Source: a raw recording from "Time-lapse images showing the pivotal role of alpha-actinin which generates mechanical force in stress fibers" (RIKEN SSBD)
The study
The authors work with mouse C2C12 myoblasts expressing either an shRNA against all four isoforms of the actin crosslinker alpha-actinin (a knockdown, not a knockout) or a non-targeting shRNA. The dataset combines confocal time-lapse of stress fibers, FRAP of GFP-actin, and phase-contrast migration movies on fibronectin-coated glass or 2.3 kPa polyacrylamide gel.

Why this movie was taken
It is one of several recordings of a single-cell migration assay, collected so that knockdown and control cells can be compared on stiff and soft substrates. This one shows live knockdown cells, seeded sparsely on the soft gel and grown overnight. Grey is phase contrast (37 C, 5% CO2); there is no fluorescent marker. Single panel, 0.441 µm per pixel, field 353 x 265 µm; 25 frames, 10 min apart, 0 to 240 min. No stimulus or drug is recorded. Of 7 focal planes 2 µm apart, the sharpest overall is shown throughout. Contrast is fixed, so bright halos can clip; drift and background are uncorrected. Whole-field brightness changes are probably instrumental, and stationary blurred rings or shading probably optical or out-of-focus material (both inferred). Movement between frames is not seen.

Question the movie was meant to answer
How do alpha-actinin knockdown myoblasts behave on a soft substrate over 4 hours, in shape, protrusions and position?

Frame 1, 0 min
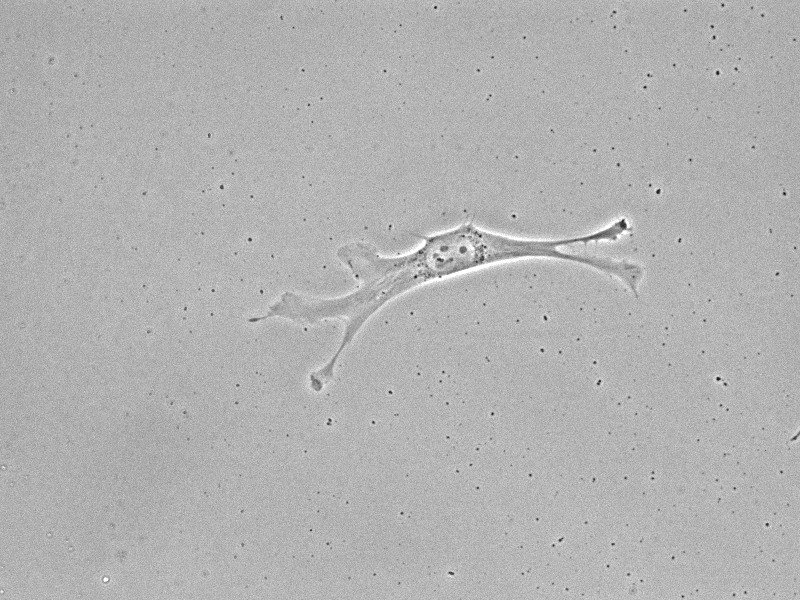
A lone C2C12 myoblast, depleted of alpha-actinin, is holding itself stretched between several anchored arms on the soft gel. Myoblasts normally crawl by polymerising actin at a leading lamellipodium, gripping fibronectin through integrin adhesions and pulling with myosin-driven stress fibers. Alpha-actinin crosslinks those fibers and helps couple them to adhesions, so the movie asks whether a cell short of it can still choose a front, brace against a compliant 2.3 kPa surface and release its rear.

At this moment the cell spans roughly 175 µm and has no single front. Two thin arms diverge on one side of the nucleus; on the other, the cell splits into a broad, ragged-edged process, a narrow arm with a dense swollen tip, and a thin, rounded lobe that looks like a lamellipodium. The smooth concave edges between these ends suggest cortical tension strung between adhesions, so some contractility probably remains, although neither adhesions nor force are measured here. The nucleus, with several dark nucleoli, sits in the thicker body among dark granules, probably vesicles or lipid droplets. The cell is well spread, with no rounding or blebbing to suggest distress or division. A single frame cannot tell which arms are advancing and which are retracting tails.

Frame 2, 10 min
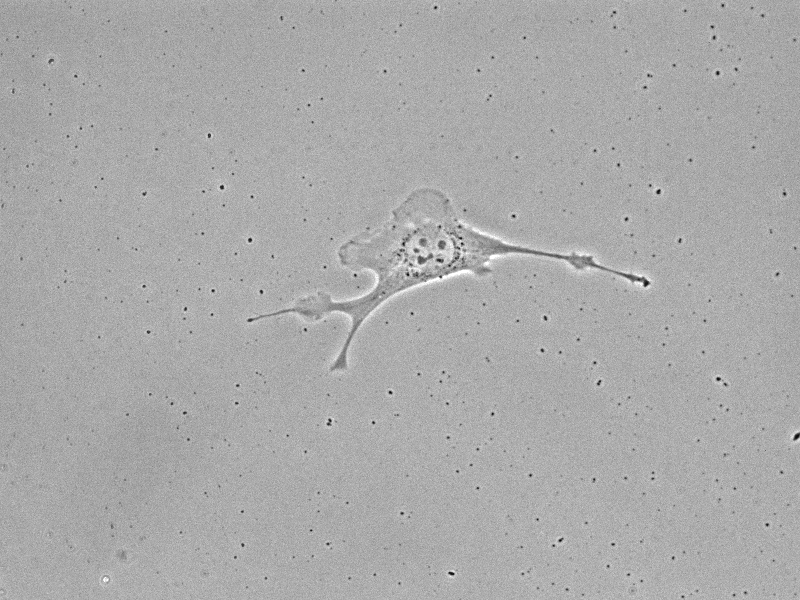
The cell is starting to pick a front, and on its flank rather than at the end of an arm. A thin, fan-shaped lamellipodium now bulges nearly 20 µm from what was a taut concave edge beside the nucleus, and the sheet toward the earlier rounded lobe has filled in, supporting that lobe's reading as lamellipodial. Branched actin growth, probably Rac- and Arp2/3-driven, can evidently still proceed at low alpha-actinin.

Meanwhile the arms are giving way. The two opposite the lobe have become one straight, thin process with a swelling along it; whether one retracted or they merged happened between frames. The broad process has narrowed to a thread with a similar swelling, its far tip still held in place, and the third arm has shortened by about 10 µm. Contraction and adhesion release probably returned cytoplasm and membrane to the body. The nucleus has shifted about 10 µm toward the lobe side and looks rounder, suggesting less stretch along the old axis.

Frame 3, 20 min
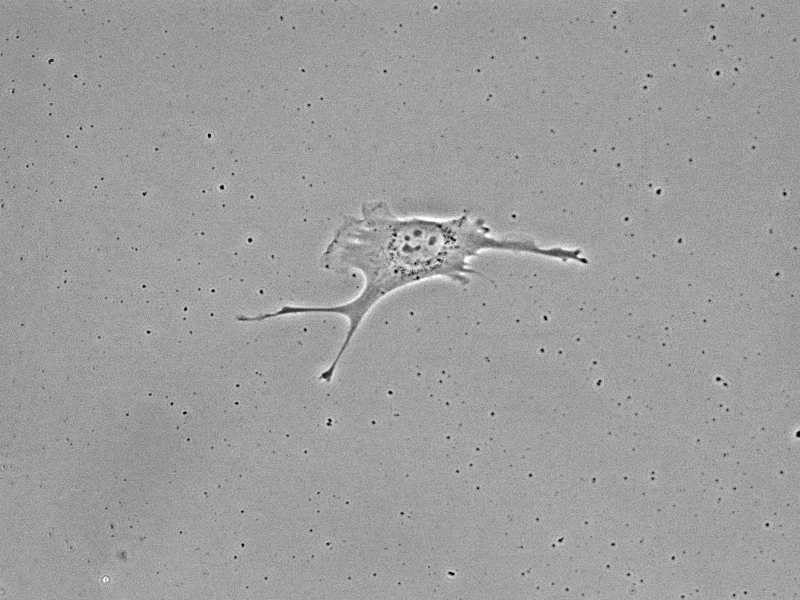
The cell is releasing its rear and shifting toward the lobe side. The single long process opposite the lobe has shortened by about 29 µm, its tip now lying near where the mid-arm swelling had been. That suggests the outer adhesion let go and myosin pulled the stretch beyond the swelling inward, though recoil of stored tension would look the same at this interval. Small spikes and a fine thread at its base are probably retraction fibers or short filopodia.

The flank lamellipodium did not last, so the earlier reading of it as the emerging front was premature: it has collapsed to a taut edge beside the nucleus, leaving a small ruffle nearer the lobe. Its protrusion probably outran stable adhesion. The neighbouring sheet has instead advanced roughly 7 µm, with a dark, folded margin suggesting ruffling. Both arms on that side have lengthened by 4–6 µm, so they are not simply retracting tails. The nucleus has followed by about 6 µm, and its nucleoli pattern has turned roughly 20°.

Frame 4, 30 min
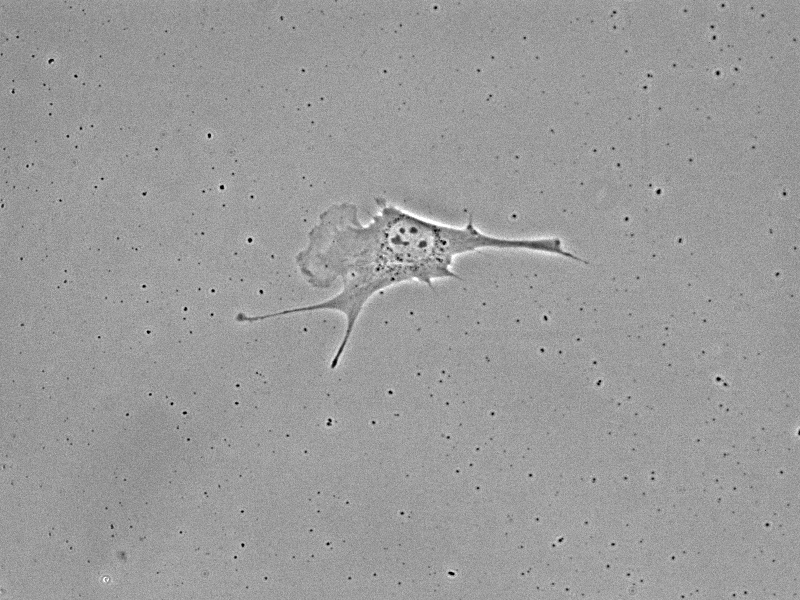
The cell is consolidating one front: the sheet between the flank and the two arms has become a broad, flat lamellipodium. Its scalloped margin has advanced about 11 µm and spread into the notch beside the arms, while the flank ruffle has shrunk to a small tuft. Sustained Rac- and Arp2/3-driven branching could produce this, and a sheet this flat is probably gripping the gel, so low alpha-actinin has not prevented persistent protrusion here.

The rear is contracting while still partly attached. The thick process has drawn back roughly 12 µm, leaving a thin thread to its previous tip, probably a retraction fiber held by a remaining adhesion.

The third arm has lost about 7 µm and its splayed end, so its earlier extension was transient; the other arm holds its tip as its shaft thins. The nucleus has moved about 4 µm frontward and its nucleoli pattern has turned roughly 25°, probably from uneven cytoskeletal pull as the body reorients.

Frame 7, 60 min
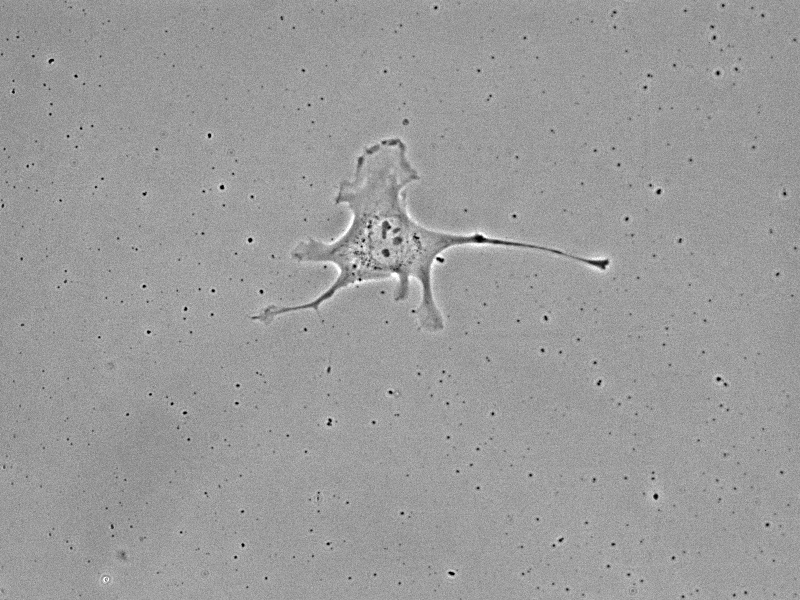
The cell has abandoned the front I called persistent and built another on the flank. Within 10 min the broad sheet collapsed to a narrow, ruffle-tipped arm, while the small flank tuft regrew into a lamellipodium that now reaches about 30 µm beyond its earlier position, its dark, beaded edge suggesting ruffles. Actin assembly is evidently vigorous, but each front is short-lived. Weak coupling of actin to adhesions at low alpha-actinin could explain that, though control myoblasts may switch too.

The thick process is not simply a retracting rear, as I had suggested: its tip has advanced steadily by about 22 µm, first along the thread and then past it. On the side opposite the new front, two spikes became blunt fingers, one now a flared arm. The third arm drained in the last 10 min to a thread almost too thin to see. It leaves a bead near its old tip and a short spur on the neighbouring arm, each with a trace of thread pointing toward the other, so the bead is probably still tethered by a retraction fiber.

The nucleus has moved about 8 µm away from the thick process, and its nucleoli have turned roughly a quarter turn in the same sense as the front shifted, probably dragged by the reorganising cytoskeleton.

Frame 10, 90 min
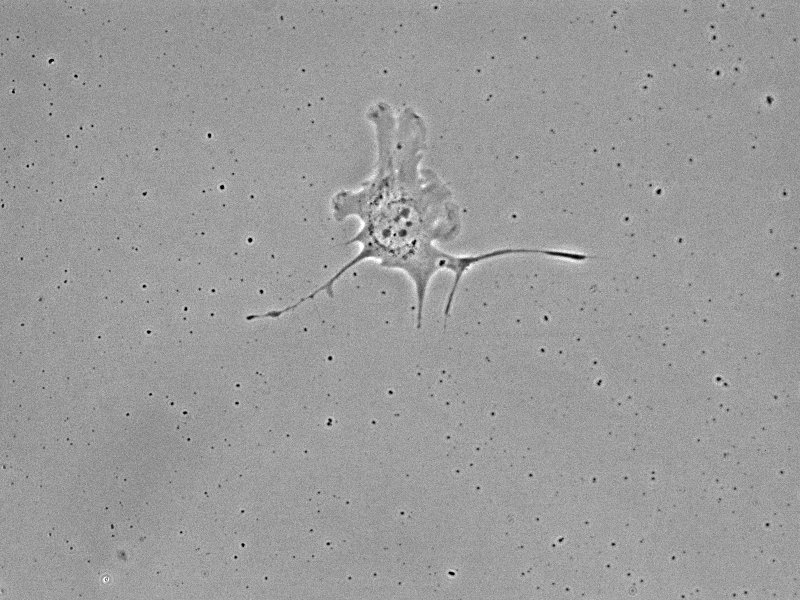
The cell is committing to the flank front and beginning to move toward it. The lamellipodium has advanced about 5 µm every 10 min, 16 µm in all, and the nucleus has followed by about 6 µm. My remark that each front is short-lived was therefore too general. By 90 min the sheet has split into two strap-like lobes, with ruffled lobes on both sides, so protrusion persists but is divided, perhaps because adhesion or actin crosslinking is uneven.

The rear is turning from protrusions into tails. The former front arm thinned and withdrew about 24 µm. Opposite the new front, the flared arm first lengthened, then tapered and shortened by about 16 µm; its neighbour tapered to a point. The long process drew in about 12 µm after 70 min, leaving a thread. The arm beside the drained third arm is now beaded but still holds its tip, while the third arm's bead has crept about 5 µm toward it, so adhesion release is piecemeal and slow.

The nucleoli turned roughly another 45° in the same sense, although the main front kept its direction, so front switching alone probably does not drive the rotation.

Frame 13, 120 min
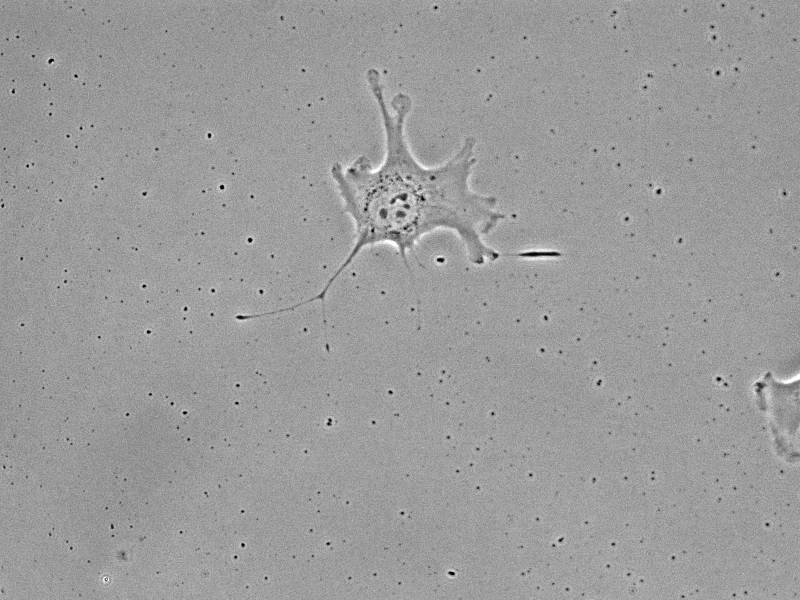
The cell is switching fronts again, so my statement that it was committing to the flank was premature. The two flank straps still lengthened, the longer by about 15 µm, but thinned into club-tipped arms. Meanwhile the ruffled sheet beside the nucleus spread through rounded lobes into a flat, spiky fan that gained roughly 19 µm toward the old long process. The lobes on the opposite side grew, then shrank back by 120 min, probably as tension and competition for actin favoured the fan.

The long process gave way between 100 and 110 min: its shaft drained to a fine thread, leaving an 18 µm spindle on the gel, joined to the fan by that thread. The spindle's adhesion evidently outlasted the shaft. One tapered tail vanished and its neighbour became retraction fibers. The beaded arm instead holds, and a thread about 23 µm long now visibly joins its shaft to the third arm's bead, which has slid another 5 µm inward; the cell is evidently still reeling in that old arm.

The nucleus moved some 8 µm toward the flank, mostly after 110 min, with little further rotation. A second cell has entered with a ruffled margin, too distant for contact to explain the switch.

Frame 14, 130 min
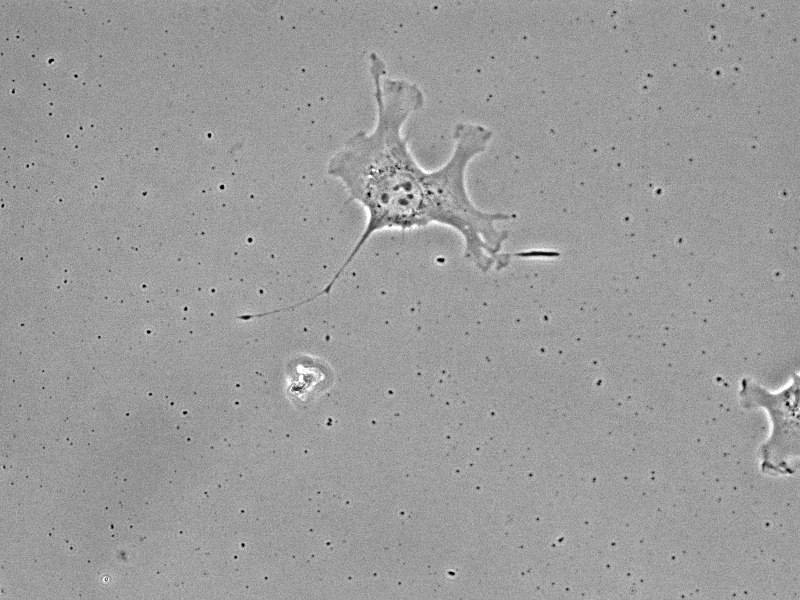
The cell is pushing outward on the flank again, so my reading at 120 min that the fan was winning looks premature. One club-tipped strap has flared into a flat sheet about 17 µm wide, the longer strap has gained about 7 µm, and the shrunken lobes away from the fan have spread into one smooth sheet that fills the notch beside the straps. The clubs were evidently not spent tails, and branched actin growth probably restarted in them.

The fan has divided into a flared arm and a folded, ruffled arm with a thin spike, a taut edge bowing between them. Tension probably drew in poorly anchored membrane.

The rear is releasing. The retraction fiber is reduced to stubs. The third arm's thread has faded, but its bead slid another 4 µm toward the beaded arm, so the tether is still pulling and has only thinned. The beaded arm's main tip still holds while the nucleus shifts about 6 µm flankward without clear rotation.

The second cell extends further inward. A refractile clump, probably a dead cell settling, lies clear of the myoblast.

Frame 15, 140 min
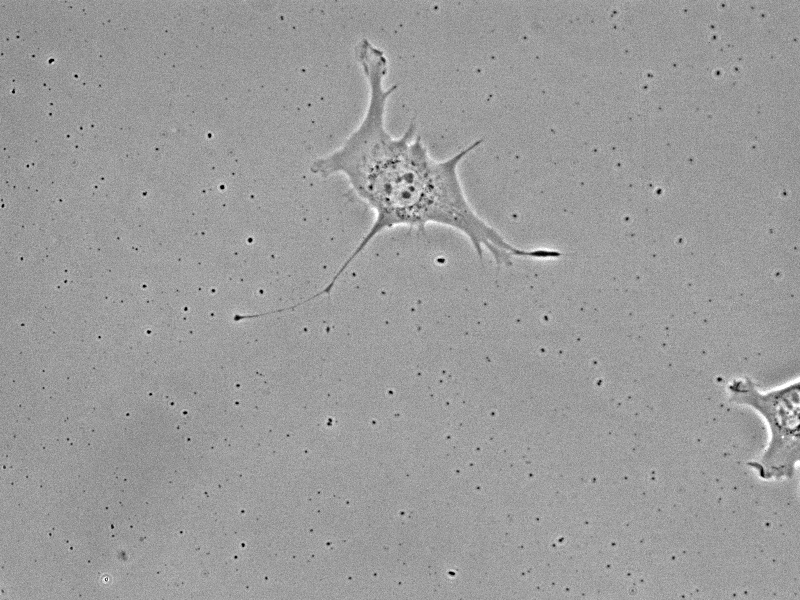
The cell is pulling in most of its broad sheets and concentrating protrusion in one flank arm. The longer strap has advanced about 8 µm and opened into a ruffled tip, while its wider neighbour has gone, leaving spikes along the edge, probably retraction fibers. The 130-min flare was therefore transient. The sheet away from the fan has narrowed to a blunt arm although its tip gained about 7 µm, and the flared fan arm has tapered to a point. Such widespread narrowing suggests cortical contraction outpaced actin assembly where adhesion was weak.

The folded fan arm has drawn into a taut strand that runs straight into the spindle, so it has probably grown out along the thread that joined them and taken the old tip back. The spindle's tip and the beaded arm's tip both hold, so the cell stays anchored on two sides while its nucleus shifts about 4 µm flankward without clear rotation.

The refractile clump has disappeared, so it was probably floating rather than settling. The second cell remains out of contact.

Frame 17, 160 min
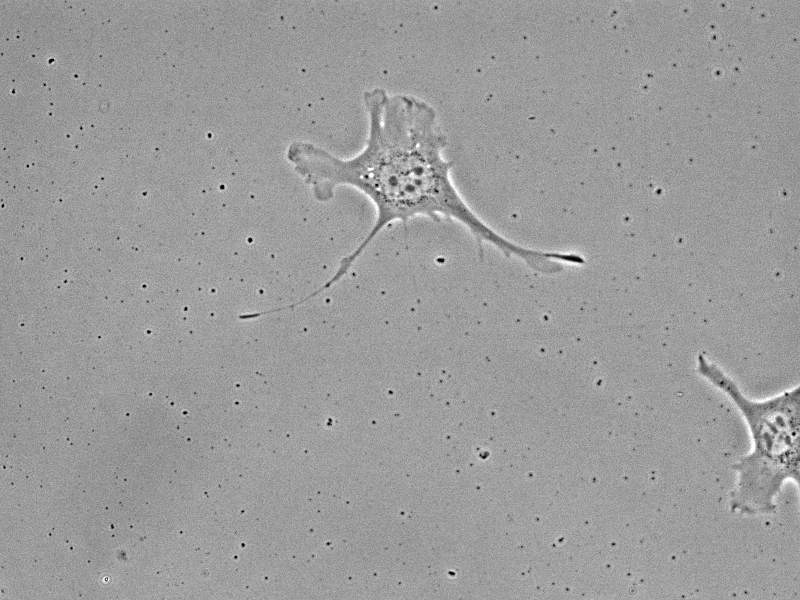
The cell has pulled in the flank arm I thought was taking over and rebuilt broad lamellipodia beside it. That arm first thinned to a dark strand with its tip still held, then shortened by about 22 µm once the tip let go. The pointed fan arm had withdrawn by 150 min, and in the next 10 min a wide, ribbed sheet filled the spiky flank edge, advancing about 20 µm overall. The blunt arm also flared into a ruffled paddle, extending about 12 µm. Branched actin growth probably restarted as retraction freed membrane and actin. Bright vacuoles near the nucleus may be macropinosomes from folding ruffles.

The spindle is again a live tip: it moved outward about 11 µm and grew a flat lobe beside it. The beaded arm's tip holds while a swelling appears along its shaft, and the third arm's bead raced about 13 µm toward that shaft, several times its earlier pace, as if its last grip on the gel had failed. Pulled in several directions, the nucleus moved only about 4 µm flankward. The second cell's arm extended about 20 µm toward this one, still without contact.

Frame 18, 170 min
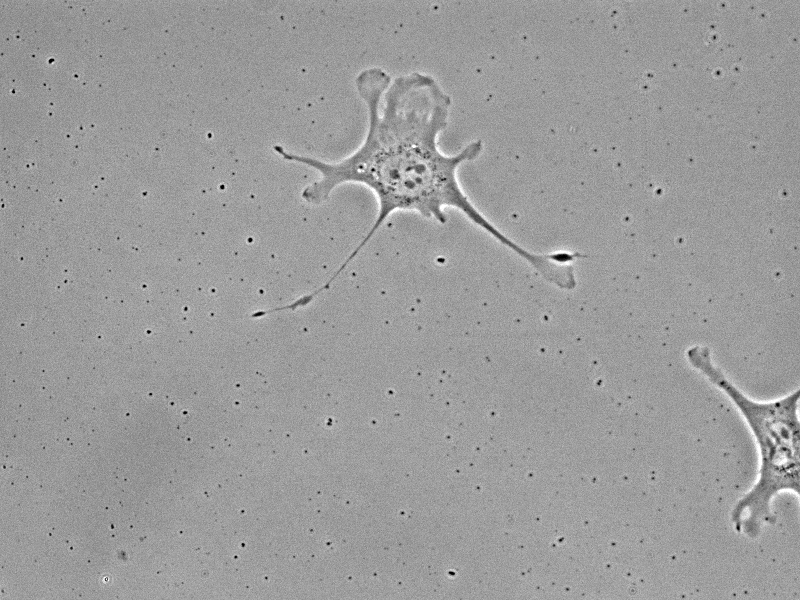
The cell is keeping its flank lamellipodium going while protruding on other sides. The broad sheet and the club-shaped arm beside it each advanced about 9 µm, and curved bands inside the sheet suggest ruffles folding back. Where the edge had been spiky, toward the old fan, a new blunt arm grew about 15 µm, so branched actin assembly is still starting at several sites. The paddle instead divided into a thin, dense-tipped arm and a short lobe, probably because contraction drew in the weakly gripped membrane between them.

The far arm is renewing its tip: its flat lobe spread about 10 µm while the dense spindle shortened, leaving a thread. The beaded arm is starting to yield, its tip slipping inward about 6 µm. Its swelling now lies some 24 µm farther out, through outward cytoplasmic transport or formation of a new bead. The third arm's bead has reached the beaded shaft and is no longer separate, so the cell has recovered what remained of that arm.

With pulls still opposed, the nucleus moved only about 2 µm. The second cell's arm flared at its tip and edged closer, but remains out of contact.

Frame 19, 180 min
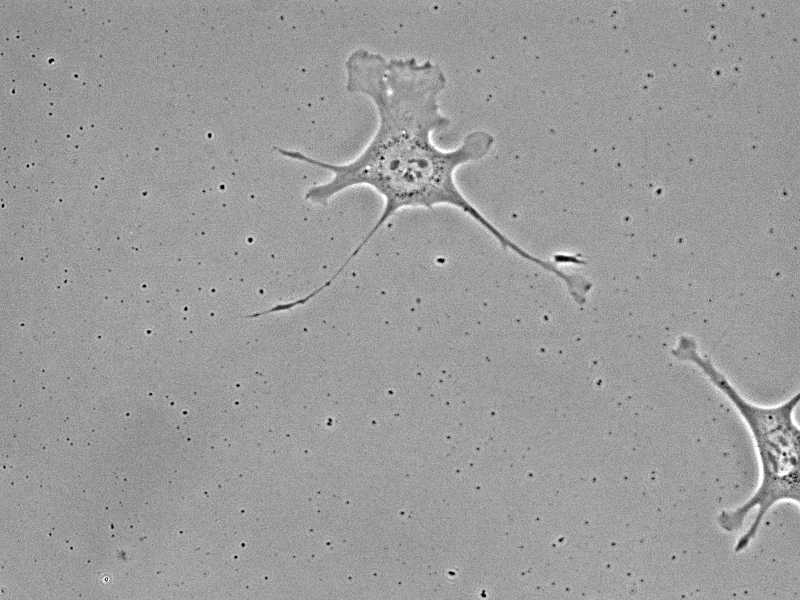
The cell is joining its flank protrusions into one broad front, while its far arm also keeps growing. The club-shaped arm flared and advanced about 10 µm. The neighbouring sheet gained about 7 µm, and the gap between them filled except for bright spots along the seam, possibly trapped folds or vacuoles. Branched actin probably spread sideways from both edges, and the serrated margin suggests ruffles or short spikes. Opposite the flank, the spiky edge has smoothed as the nucleus moves about 3 µm flankward, fitting weak net forward pull.

The far arm has narrowed but lengthened about 8 µm beyond its earlier lobe. The old spindle now lies beside it, frayed and with no clear bridge, so it may be detaching after all. The beaded arm's swelling moved about 9 µm farther out as its dense tip thinned to a thread, so my remark that it was yielding looks premature.

The second cell extended about 6 µm, reducing the gap to roughly 45 µm. This approach alone does not show that the cells sense each other.

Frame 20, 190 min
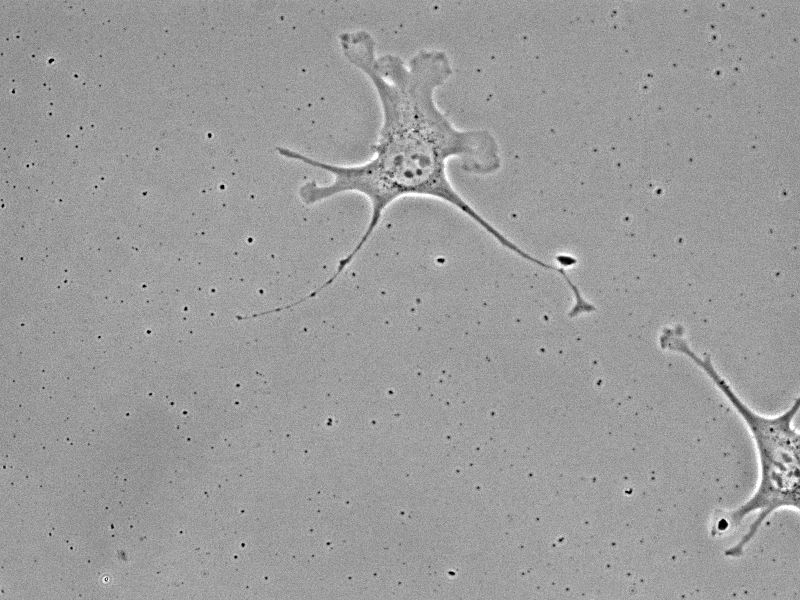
The cell's joined front has come apart again, so my 180-min reading was premature: the seam opened into gaps, leaving a narrow arm, a small lobe and a wider lobe. All three still push outward, the arm by about 7 µm and the wider lobe by 4 µm, while the blunt arm beside the nucleus, on the far-arm side, spread into a new flat, folded paddle. Protrusion is thus divided rather than failing, probably because tension drew in weakly gripped membrane between better-anchored sites.

The body is following. The rear edge drew up about 7 µm into one smooth arc and the nucleus moved about 2 µm flankward. The beaded arm's outer swelling vanished and a bead now lies some 33 µm closer to the body, suggesting contents draining inward, although the thread's tip still holds. The far arm's lobe collapsed to a forked strand kinked beside the compacted spindle, where an adhesion may pin it.

The second cell extended about 7 µm, narrowing the gap to roughly 30 µm, still without contact.

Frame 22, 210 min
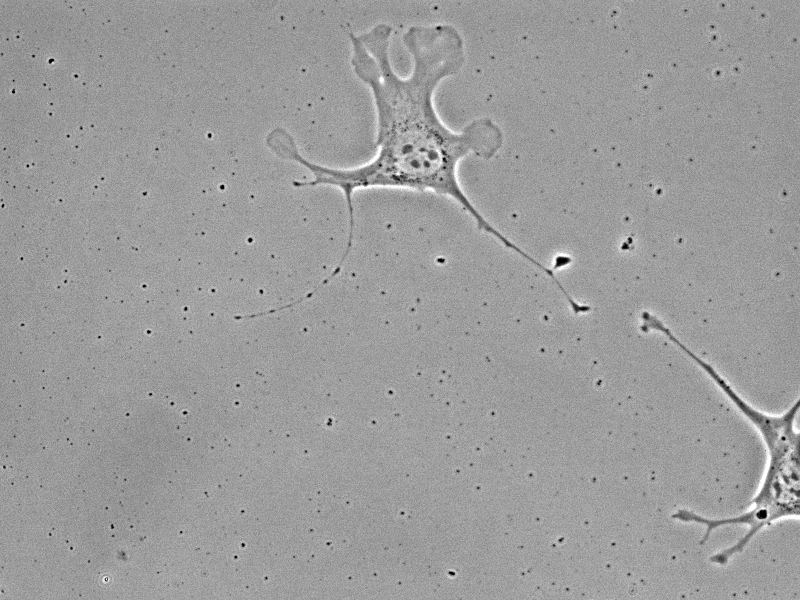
The cell is strengthening its flank front with two of its three lobes while the third arm fails. The wider lobe advanced about 13 µm and spread from roughly 19 to nearly 30 µm across, and the small lobe gained about 15 µm. The arm beside them first thinned to a dense-tipped strand, then left only a fine thread as a flat sheet opened near its base, probably because the emptied arm's membrane and actin were reused. A deep, smooth notch separates the lobes, so the front remains divided.

Elsewhere protrusion is being redistributed: the paddle swept rearward, then rounded up farther forward, and one pointed side arm flared as its blunt neighbour shrivelled.

The nucleus moved about 5 µm, partly flankward, yet both rear tips hold. The beaded arm's base slid roughly 13 µm sideways, bending its thread, which suggests attachment along its length. The far arm's kink has nearly straightened, weakening my idea that it is pinned beside the spindle. The second cell is now about 26 µm away, still without contact.

